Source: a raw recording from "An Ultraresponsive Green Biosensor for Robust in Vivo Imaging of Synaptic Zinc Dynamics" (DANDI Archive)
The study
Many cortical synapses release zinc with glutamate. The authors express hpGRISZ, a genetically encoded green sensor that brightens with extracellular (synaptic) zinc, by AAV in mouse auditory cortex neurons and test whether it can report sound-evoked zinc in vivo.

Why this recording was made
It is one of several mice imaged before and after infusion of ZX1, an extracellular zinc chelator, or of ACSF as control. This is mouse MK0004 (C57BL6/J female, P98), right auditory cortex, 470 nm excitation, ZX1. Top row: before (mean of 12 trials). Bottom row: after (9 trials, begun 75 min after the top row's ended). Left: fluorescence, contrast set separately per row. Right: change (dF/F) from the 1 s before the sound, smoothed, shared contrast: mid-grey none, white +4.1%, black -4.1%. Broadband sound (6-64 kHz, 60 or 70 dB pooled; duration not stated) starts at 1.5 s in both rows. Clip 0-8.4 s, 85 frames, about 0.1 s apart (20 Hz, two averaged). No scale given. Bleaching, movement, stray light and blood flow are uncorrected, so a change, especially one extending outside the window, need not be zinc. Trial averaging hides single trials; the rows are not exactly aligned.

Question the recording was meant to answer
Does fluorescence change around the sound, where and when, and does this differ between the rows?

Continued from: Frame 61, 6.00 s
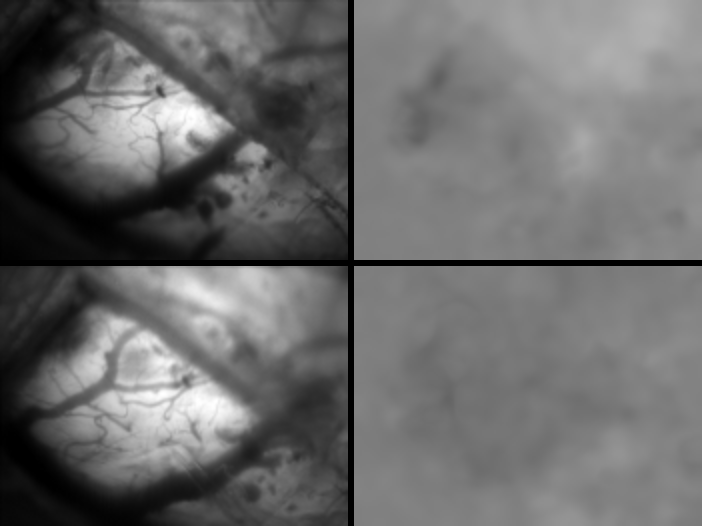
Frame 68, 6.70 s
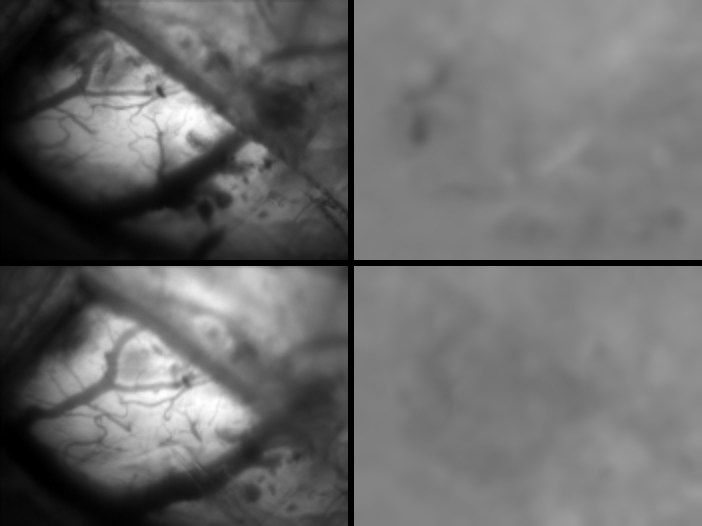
The dark spot among the fine branches before ZX1 deepens again, 5.2 s after sound onset, to about -1.3%, and its darkest point moves away from the upper vessel along those branches. It now covers the place where the pale spot stood earlier. Filling that shifts from one small vessel to the next could do this, but a dark focus replacing a pale one also fits a changing tissue shift. The spread toward the upper vessel noted at 6.00 s has partly reversed and is weaker evidence for filling along connected vessels.

The pale spot near the large vessel's far end fades by about 6.5 s; a thin pale streak then sharpens along that vessel within 0.2 s, as a faint dark line emerges along the lower window border and dark patches deepen beyond it. Several edges sharpening together fit a small displacement or a focus change better than separate vessel responses, and a streak confined to a vessel is not what synaptic zinc would produce.

Most of the cortex before ZX1 stays at baseline. After ZX1 its dimming eases to about 0.2% by the end, while the paler tissue around the lower border fluctuates. Neither row shows a zinc-like focus.

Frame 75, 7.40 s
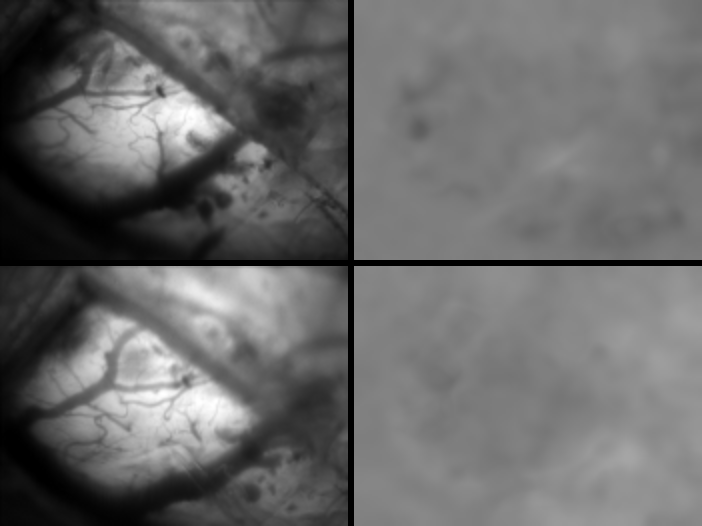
Slow drift in blood, position or bleaching probably still governs both rows 5.9 s after sound onset, with no new zinc-like response. Before ZX1, the dark spot among the fine branches shrinks and weakens, as expected if a local dilation or shift is reversing. Tissue outside the window loses its earlier pallor and darkens on the side beyond the large vessel, the dark patches past the lower border persist and broaden, and the cortex starts to slip below baseline with them, to about -0.2%. Dimming that extends this far beyond the exposed cortex points to bleaching, stray light or a wider blood change rather than sound-evoked blood flow alone.

The pale streak along the large vessel weakens by 7.0 s, then returns, so the discrete shift I proposed at 6.70 s looks more like recurring vessel-edge fluctuation.

After ZX1, the drift goes the other way: the cortex comes back to within about 0.1% of baseline, tissue outside the window brightens to about +0.7%, and a pale area returns near the far end of the large vessel. Its recurrence there under the chelator again favours a vascular or movement cause over synaptic zinc.

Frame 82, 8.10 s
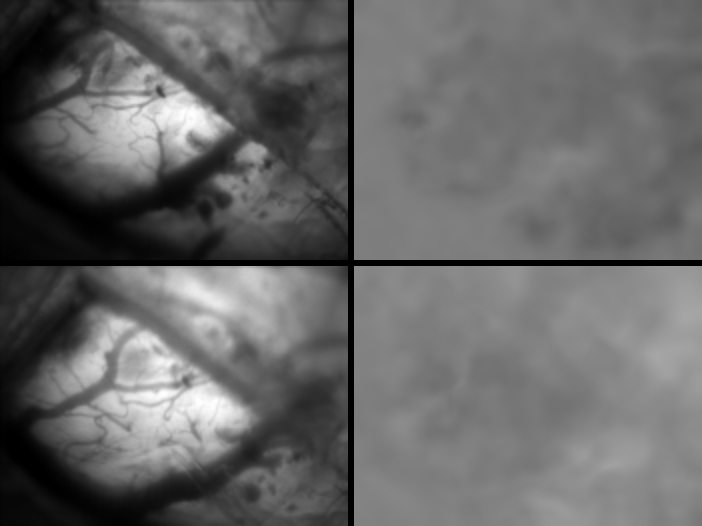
Slow, non-synaptic drift probably still governs the fluorescence 6.6 s after sound onset, and the two rows now drift in opposite directions outside the window. Before ZX1, tissue beyond the large vessel darkens further, and the exposed cortex dims a little with it. After ZX1, the corresponding outer tissue stays pale or brightens slightly, while the cortex remains faintly dark. Bleaching, which I suggested for the widespread dimming, would not brighten tissue, so changing stray light, position or regional blood must also contribute. Lost synaptic zinc cannot readily explain a row difference that is largest outside the cortex.

Before ZX1, the streak along the large vessel sharpens until 7.9 s, then blurs within 0.1 s, again like a fluctuating vessel edge. The dark spot among the fine branches continues to fade, consistent with a reversing local dilation or shift. After ZX1, a faint pale line appears along the upper vessel, probably from slight movement. Neither row shows a late zinc-like focus.

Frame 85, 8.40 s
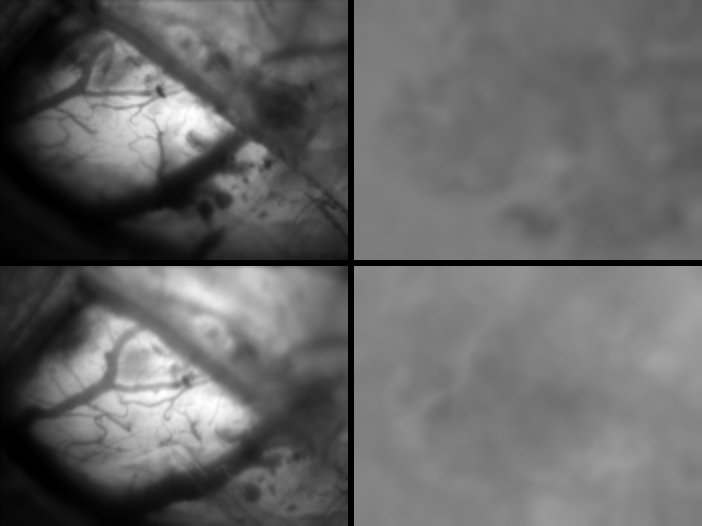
The tissue ends the clip, 6.9 s after sound onset, still in slow non-synaptic drift rather than back at baseline. Before ZX1, the cortex sinks to about -0.6%, its lowest point, together with tissue outside the window, so the dark spot among the fine branches blends into it, while a dark patch past the lower border sharpens. After ZX1, the cortex is only about 0.2% down and the outer tissue stays pale; the pale line along the upper vessel persists and lengthens toward the upper window edge, with a dark patch beside its lower end by 8.4 s. Narrowing of the vessel would expose brighter cortex and make such a line, but the dark partner favours a small shift.

Over the whole clip, the clearest row difference was the abrupt brightening just after sound onset, about three times stronger in mid-cortex before ZX1. It was greatest at the dark lower border and outside the window, and a weaker copy with a similar layout followed the sound after ZX1. Movement and stray light explain that better than chelated zinc. A small or diffuse zinc response may be hidden beneath it, so these uncorrected maps neither demonstrate nor exclude sound-evoked zinc release in this mouse.

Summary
HpGRISZ on auditory cortex neurons brightens when zinc reaches it outside the cell, as when synapses release zinc with glutamate. ZX1 should bind that zinc first. Haemoglobin absorbs the same light, so blood and movement also change the signal.

The cortex stayed near baseline until the sound at 1.5 s, apart from a slow decline before ZX1. Fringes along vessels and window borders then showed a small movement in both rows. At 1.6 s, before ZX1, brightening passed +4.1% within one 0.1 s step at the dark lower border and outside the window, with about +1% in mid-cortex. It decayed in place, still saturated at 1.9 s, much weaker by 2.6 s and nearly gone by 2.9 s. After ZX1, a weaker brightening with a similar layout appeared at 1.6 to 1.7 s, about +0.35% in mid-cortex, and had left mid-cortex by 1.9 s.

Later changes were slow. Before ZX1, the cortex dipped to -0.3% at 3.0 to 3.6 s, returned to baseline by about 4.5 s and sank to -0.6% at 8.4 s; tissue outside the window rose to about +1.7% near 5 s. After ZX1, the cortex dipped to about -0.5% near 3 s and -0.4% near 6 s. A dark spot before ZX1 and a pale patch after ZX1 lay near vessels or the window border.

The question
The movie answers partly. Fluorescence clearly changes around the sound: it rises at 1.6 s, fades by about 2.9 s and is followed by slow drifts. The rows clearly differ: the early brightening is about three times stronger in mid-cortex before ZX1 (compare the rows at 1.7 s) and lasts longer.

It does not show that the difference is zinc. The brightening is strongest at the dark border and outside the window, while cortex between vessels forms no distinct bright focus, and the weaker brightening under ZX1 has a similar layout. Movement or another optical change is likelier, though a small diffuse zinc rise could be hidden. With one mouse, trial averages and no ACSF control here, the effect of ZX1 cannot be separated from elapsed time or arousal.

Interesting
1. The early disturbance shrank after ZX1: peak displacement roughly halved and mid-cortex brightening fell to about a third. The mouse may have startled less through habituation, altered arousal or an effect of the drug. I am confident of the difference, not its cause. Single trials with face and body video, and an ACSF group, would test this.

2. The brightening outlasted most of the displacement. Cortex rose by nearly 2% on average at 1.7 s while its fine detail gained only about 0.4% in contrast, as if light had been added over the tissue rather than the sensor made brighter. The darkest outer corner looks near baseline only because dim areas are damped in the maps; its fluorescence rose by about 4% at 1.9 s. Uneven stray or scattered light therefore fits, with blur or squeezed veins as alternatives. Confidence is moderate. Imaging with the excitation light off, isosbestic or reflectance imaging and a zinc-insensitive sensor would help to separate these.

3. The cortex dimmed from about 1 s after the sound in both rows. Before ZX1, this was no more than a continuation of the pre-sound decline. After ZX1, it was new and partly reversed, so blood flow may contribute, but tissue outside the window dimmed as much. Confidence that it is sound-evoked blood flow is low. Silent trials, with haemoglobin imaging at 530 nm and vessel-diameter measurements, would test it.

